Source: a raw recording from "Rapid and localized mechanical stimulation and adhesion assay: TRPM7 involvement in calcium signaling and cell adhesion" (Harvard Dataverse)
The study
The authors vibrate the gel beside human umbilical vein endothelial cells (HUVECs) with a glass probe and image intracellular calcium. One series varies gel coating to alter adhesion; another compares TRPM7 siRNA with non-targeting siRNA.

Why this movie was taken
It is one of many in the coating series. The 20 kPa polyacrylamide gel has 5% of the normal fibronectin and no crosslinker (file label FN, read as the paper's Low Fn); no siRNA. Left: DIC. Right: same field, YPet/ECFP ratio of the Cameleon sensor (higher = more calcium), log scale: blue <=1.5, cyan 2.0, green 2.7, yellow 3.7, red >=5. Brightness follows sensor fluorescence; colour in dim areas is unreliable. 40x widefield, 37 C, pixel size not recorded (about 0.4 µm, inferred). There are 18 uneven frames: every 30 s to 120 s, then 193 to 323 s at 5-10 s intervals, the last after 30 s. The stimulus falls between frames 5 and 6 while imaging is paused: per the paper, a probe 6 µm from the cell edge vibrates briefly (about 207 Hz) and is lifted. Vibration is not filmed and probe position not logged. Fluorescence was smoothed and background-subtracted, without bleach or drift correction.

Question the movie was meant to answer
Does the calcium ratio differ before and after the stimulus on this coating, and if so where and for how long?

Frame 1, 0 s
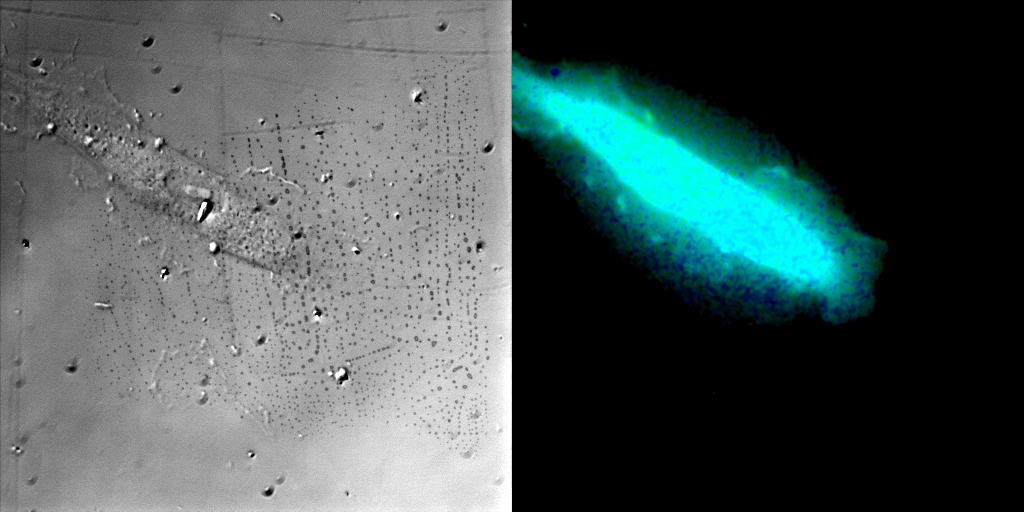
This is a single endothelial cell holding its cytosolic calcium at rest before a mechanical challenge. HUVECs normally keep free calcium near 100 nM by pumping it into the ER and out across the plasma membrane, so opening channels in either membrane can raise it within seconds. Cameleon reports this because calcium-bound calmodulin folds onto its partner peptide, bringing ECFP and YPet closer and increasing FRET.

The experiment asks whether gel vibration reaches the calcium machinery. Integrins bound to fibronectin, linked to actin, could carry the strain to stretch-sensitive channels, TRPM7 being the study's candidate, and ER release could amplify any entry. With only 5% of the usual fibronectin, fewer such links should form, so force transfer may be weak.

The cell is nonetheless attached and elongated, with a thick, granular body flanked by thin lamella, and one end leaves the field. The ratio is near 2.0 along the whole body, with no hot spot or gradient, consistent with a quiet cell, although one frame cannot establish a stable baseline. The lower-looking, speckled ratio in the lamella probably reflects scarce sensor in thin cytoplasm rather than lower calcium. The dotted rows on the gel extend well beyond the cell, so they are probably substrate features rather than adhesions.

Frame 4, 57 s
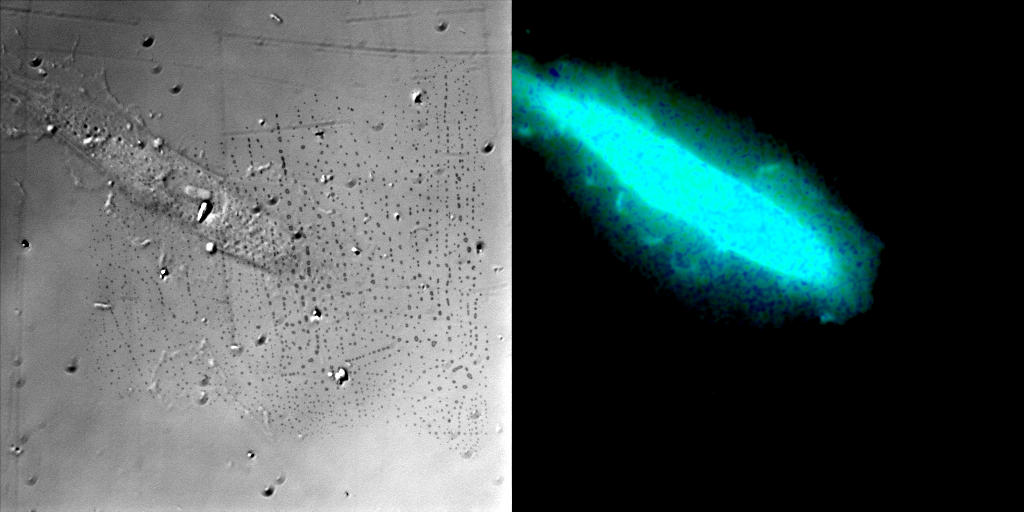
The cell is holding its calcium steady while its thin margin keeps moving. Over these four pre-stimulus frames (about 90 s by the acquisition schedule), the Cameleon ratio stays near 2.0 along the cell body, with no spike or travelling wave. Leak into the cytosol and removal by the ER and plasma-membrane pumps are therefore probably in balance. Any slight fall is close to pixel noise and could be YPet bleaching, so it is not evidence of falling calcium.

The lamella ruffles: short ridges beside the body shift and change shape from frame to frame, and one long fold seen in DIC shortens to a small remnant. The free end also pulls in slightly. Such movement probably reflects actin assembly lifting poorly anchored membrane, which then folds back, and sparse fibronectin may favour it, though this cell alone cannot show that. The ridges look brighter because folded membrane stacks more sensor-filled cytoplasm, not necessarily because calcium rises there, so later spots at the margin need the same caution.

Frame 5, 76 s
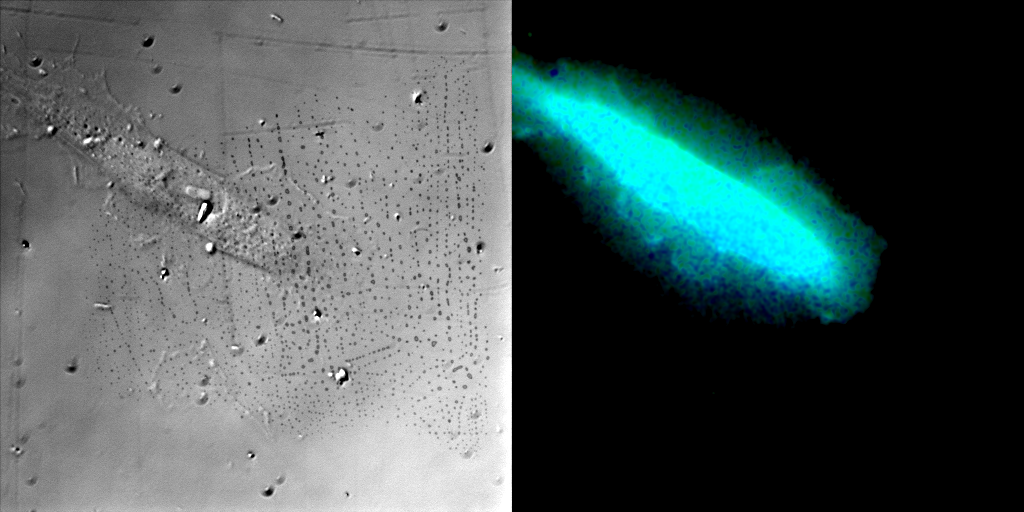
The cell reaches the last frame before the stimulus (120 s by the acquisition schedule) without a calcium spike or wave. Its body stays close to a ratio of 2.0, so uptake and extrusion still appear to match leak.

A weak tilt across the body's width, faintly present from the start, becomes clearer, with the ratio about 2.1 along one long flank and just under 2.0 along the opposite one. A real gradient this shallow is possible, but it would have to be held against diffusion across a few tens of micrometres of continuous cytoplasm. Paired high and low flanks more probably mean that the ECFP and YPet images are offset by a fraction of a pixel, so this should not count as a pre-stimulus response.

The lamella keeps remodelling: the fold that had shrunk to a remnant is replaced by longer curved folds on the same side, while bright ridges on the opposite side fade. This supports repeated, probably actin-driven ruffling that needs no visible calcium rise.

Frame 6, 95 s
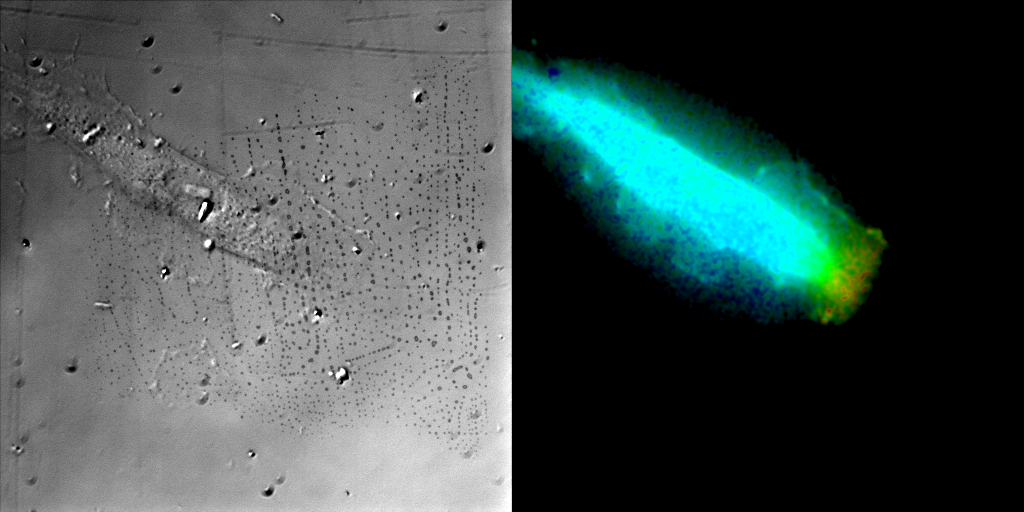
The cell has raised its calcium at the free end only, in the first frame after the vibration (193 s by the acquisition schedule). The Cameleon ratio there climbs from near 2.0 to about 3.3, with patches near 4, falls to about 2.5 at the end of the thick body, and is an unchanged 2.0 some 35 µm behind the tip. The flank next to the tip rises only slightly and the more distant, equally dim flanks not at all, so noise or a moving ruffle is unlikely to explain it.

The vibration probably strained this end most and opened channels in its membrane, although the probe's position is unknown. On fully coated gels, strain from such a probe fades across a HUVEC, and chelating external calcium abolishes most responses (PMC3203865). Buffers and pumps would capture calcium as it diffuses inward, and a continuing influx could sustain the steep gradient. Local ER release is also possible, but no body-wide wave is visible.

The tip has not collapsed, but its central edge sits about 1 µm farther in than before the pause and a new fold bends around one corner, so this end was remodelled while imaging was stopped. A small membrane tear cannot be excluded. Sparse fibronectin has not prevented a local response.

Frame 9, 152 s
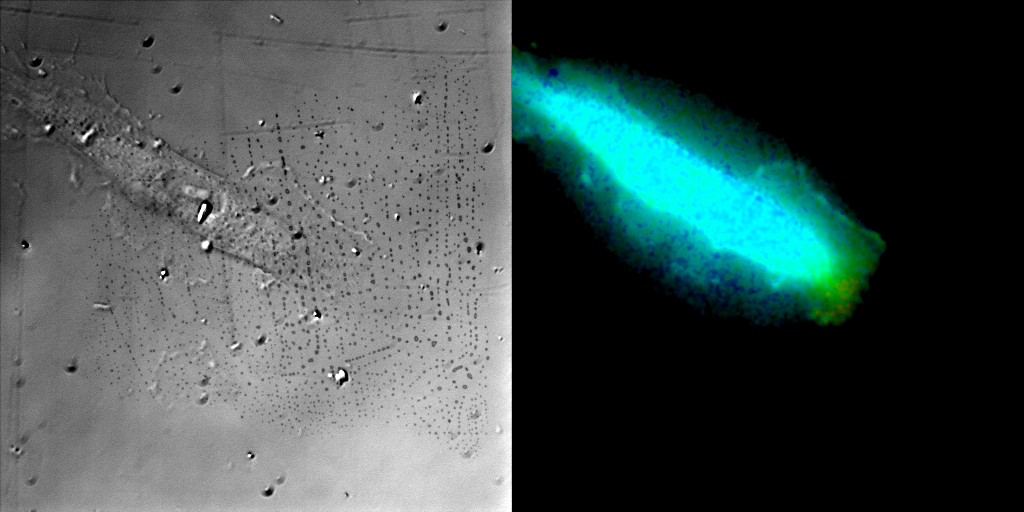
The cell's calcium rise peaks, spreads a short way inward and is then largely cleared, while the tip begins to draw back. Five seconds after the first post-stimulus image, the Cameleon ratio at the free end reaches about 3.6, with a few specks near 5, and the raised zone extends about 12 µm farther into the thick body. Within the next 15 s it retreats toward the tip, leaving about 2.5 to 2.8, highest on one side.

The late rise suggests that calcium entry or local release briefly outlasted the vibration, with diffusion carrying it inward. As that source weakened, plasma-membrane and ER pumps probably removed calcium faster than it arrived. So quick a recovery argues against a large, unsealed tear.

As calcium falls, the tip's edge retreats about 1 µm, and fine streaks appear on the gel just outside it in DIC, probably retraction fibres. In migrating cells, local calcium pulses activate myosin light chain kinase and drive edge retraction (PMC4421034), so the rise may have quickened this withdrawal, though the edge was already creeping inward before the stimulus.

The rest of the body stays near 2.0, so ER release did not visibly spread the signal; HUVECs with depleted ER stores also give mostly local responses (PMC3203865). The flank-to-flank tilt reverses, supporting image offset rather than a calcium gradient.

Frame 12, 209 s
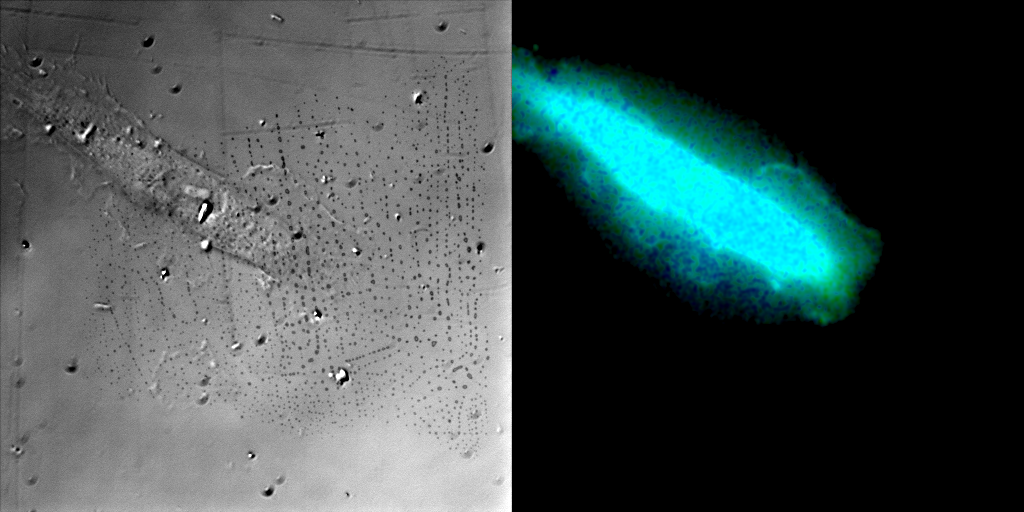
The cell clears almost all the remaining calcium from its free end, bringing the local response close to baseline. The Cameleon ratio there falls step by step from about 2.5-2.8 to roughly 2.2 over the next 30 s by the acquisition schedule, with no rebound. The higher side of the tip fades too, and the adjoining end of the thick body is back near 2.0. Bleaching would lower the ratio throughout the cell, so this loss confined to the tip is probably real.

The entry or release that raised calcium has therefore largely stopped, and pumps are probably removing what is left, helped by diffusion into the body. The body shows no delayed rise, so neither a regenerative ER wave nor strong sustained entry is evident. The fading tip signal also weakens the idea of a lasting membrane leak.

The tip keeps withdrawing by about another micrometre as its calcium nears rest, and the thin streaks remain on the gel outside it, while the long flanks hold their position. Contraction or loss of adhesion, once started, may outlast the calcium signal. Farther back along one flank the lamella forms a clearer arched ruffle, and the long fold that led to the tip's corner fades, again suggesting that ruffling does not depend on a visible rise.

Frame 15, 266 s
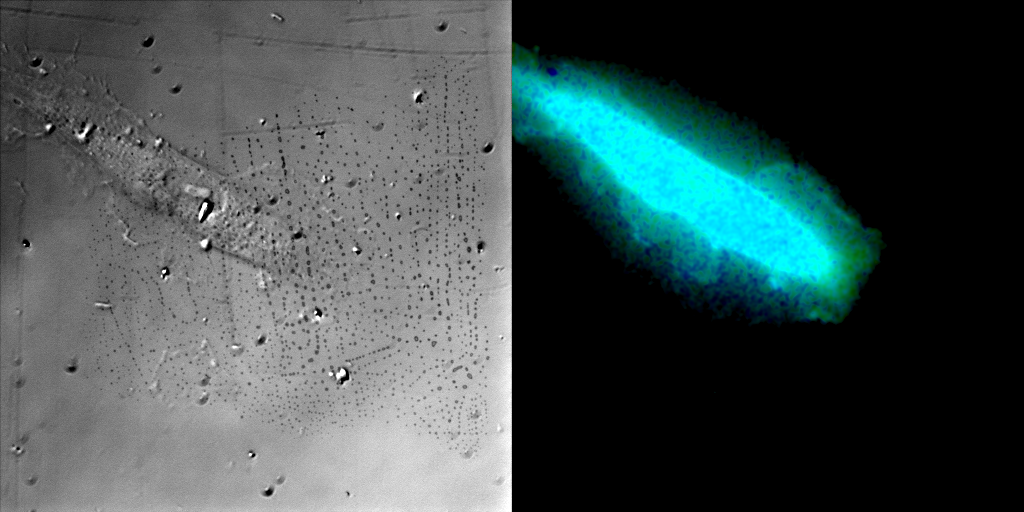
The cell has settled close to its resting calcium level, and recovery at the free end has slowed to a tail or stopped. Over another 30 s by the acquisition schedule, the Cameleon ratio at the tip only flickers around 2.1-2.3, dipping and partly returning without a clear trend, while the body stays near 2.0. Extrusion and ER uptake have probably come back into balance with leak, and pumps normally slow as calcium nears rest. A small residual entry could also hold the tip slightly high, but this dim cytoplasm cannot separate that from ratio error, since the neighbouring flank shows similar specks. No second rise or delayed wave appears, so the response remains a single local transient.

The tip's edge has stopped withdrawing and now holds within a fraction of a micrometre, so the retreat ends shortly after calcium nears rest. The lamella keeps remodelling: the arched ruffle along the flank softens and flattens, while small folds on the opposite flank brighten. Their ratio is not clearly raised, consistent with folded, thicker cytoplasm and continuing actin-driven ruffling at near-resting calcium.

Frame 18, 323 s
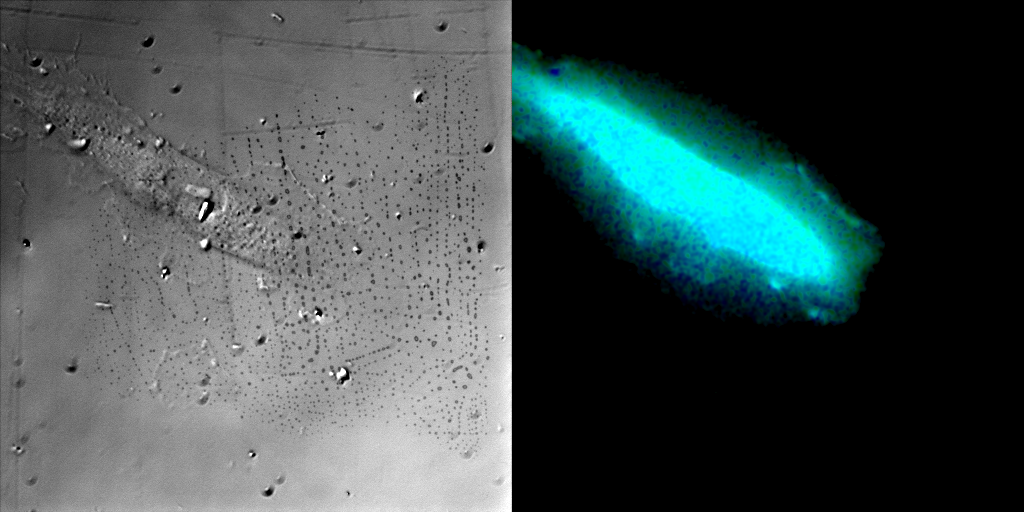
The cell ends the recording near its resting calcium, with the response over. Across this interval, 50 s by the acquisition schedule including the final 30 s gap, the Cameleon ratio at the free end settles to roughly 2.0-2.2 and the body stays near 2.0, with no second rise or wave. Influx and removal therefore appear balanced again, making lasting entry through a channel or tear less likely, although a trace in the dim tip would be missed. The changing tilt across the body still fits image offset.

Part of the tip begins to push out again, by about 1 µm on average across its edge, and the fine streaks outside it are no longer clear. Protrusion has probably resumed there once calcium was low. Along the neighbouring flank the arched ruffle gives way to a thin, longer fold running toward the tip nearer the margin, visible in both DIC and sensor fluorescence, probably by continuing actin turnover.

On this sparse coating, this cell answers the question with one local transient at its free end, mostly cleared within about a minute of the first post-stimulus image. One cell cannot identify the channel or show how adhesion affects the response.

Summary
The endothelial cell responds to gel vibration with one calcium transient confined to its free end, and that end withdraws as the calcium clears. At rest (0 to 120 s by the acquisition schedule), its Cameleon ratio stays near 2.0, so leak and pumping appear balanced. In the first image after vibration (193 s), the free end is at about 3.3. Five seconds later it is near 3.6, with a few specks near 5, and the rise extends about 12 µm farther into the thick body. The signal then falls to about 2.5-2.8 by 213 s and 2.2 by 243 s, ending at 2.0-2.2 at 323 s. The rest of the body stays near 2.0 throughout.

Strain probably opened calcium channels at this end, directly or through integrins and actin, although local ER release could contribute. Diffusion, buffering and pumps probably limited and cleared the rise. The tip's edge creeps in about 1 µm before the stimulus and another 1 µm across the pause, then retreats 2 to 3 µm by about 260 s and partly re-extends by 323 s. Calcium-activated myosin may have quickened this, but nothing here reports myosin. The lamella keeps ruffling before, during and after, probably by actin turnover.

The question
Yes for this cell: the ratio differs after the stimulus, at the free end and briefly in the adjoining body. Frames 1-5 give a flat baseline, frame 6 the first raised image, frame 7 the peak, frames 8-12 the decline, and frames 13-18 near-complete recovery. Most of the response clears within about a minute of frame 6.

The answer is partial. The true onset and duration are unknown because imaging was paused from 120 to 193 s. The dim tip makes peak values and any small residue uncertain. Probe position is unlogged, and without an unstimulated control a coincidental transient cannot be excluded, although two other cells on this coating also respond mainly at one end or edge, one of them weakly. One fully coated cell rises throughout and one uncoated cell shows no clear rise, but single cells cannot establish an effect of coating or identify a channel.

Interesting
1. The calcium rise peaks one frame after imaging resumes yet never becomes a cell-wide wave. Entry or local release may outlast strain without recruiting regenerative ER release. On fully coated gels about 80% of HUVECs respond globally, while ER depletion or phospholipase C inhibition leaves mostly local responses (PMC3203865). Confinement is clear; mechanism is uncertain. Remove external calcium or deplete ER stores in cells on this coating, and image faster.

2. The tip that had the calcium rise retreats several times faster after the peak than before the stimulus, leaves fine streaks that look like retraction fibres, stops soon after calcium nears rest, and then partly re-extends. Local calcium may drive myosin contraction or loosen sparse adhesions. The retreat is clear; the link to calcium is uncertain because the edge was already moving and the vibration itself could have broken adhesions. Image the edge with myosin inhibited or external calcium removed.

3. A bright particle beside the body shifts about 3 µm toward the off-field end, starting before the stimulus and nearly stopping by 213 s, while nearby gel marks stay still. The cell may carry it by cortical flow. Confidence is low with one particle; track coated beads with actin inhibited.

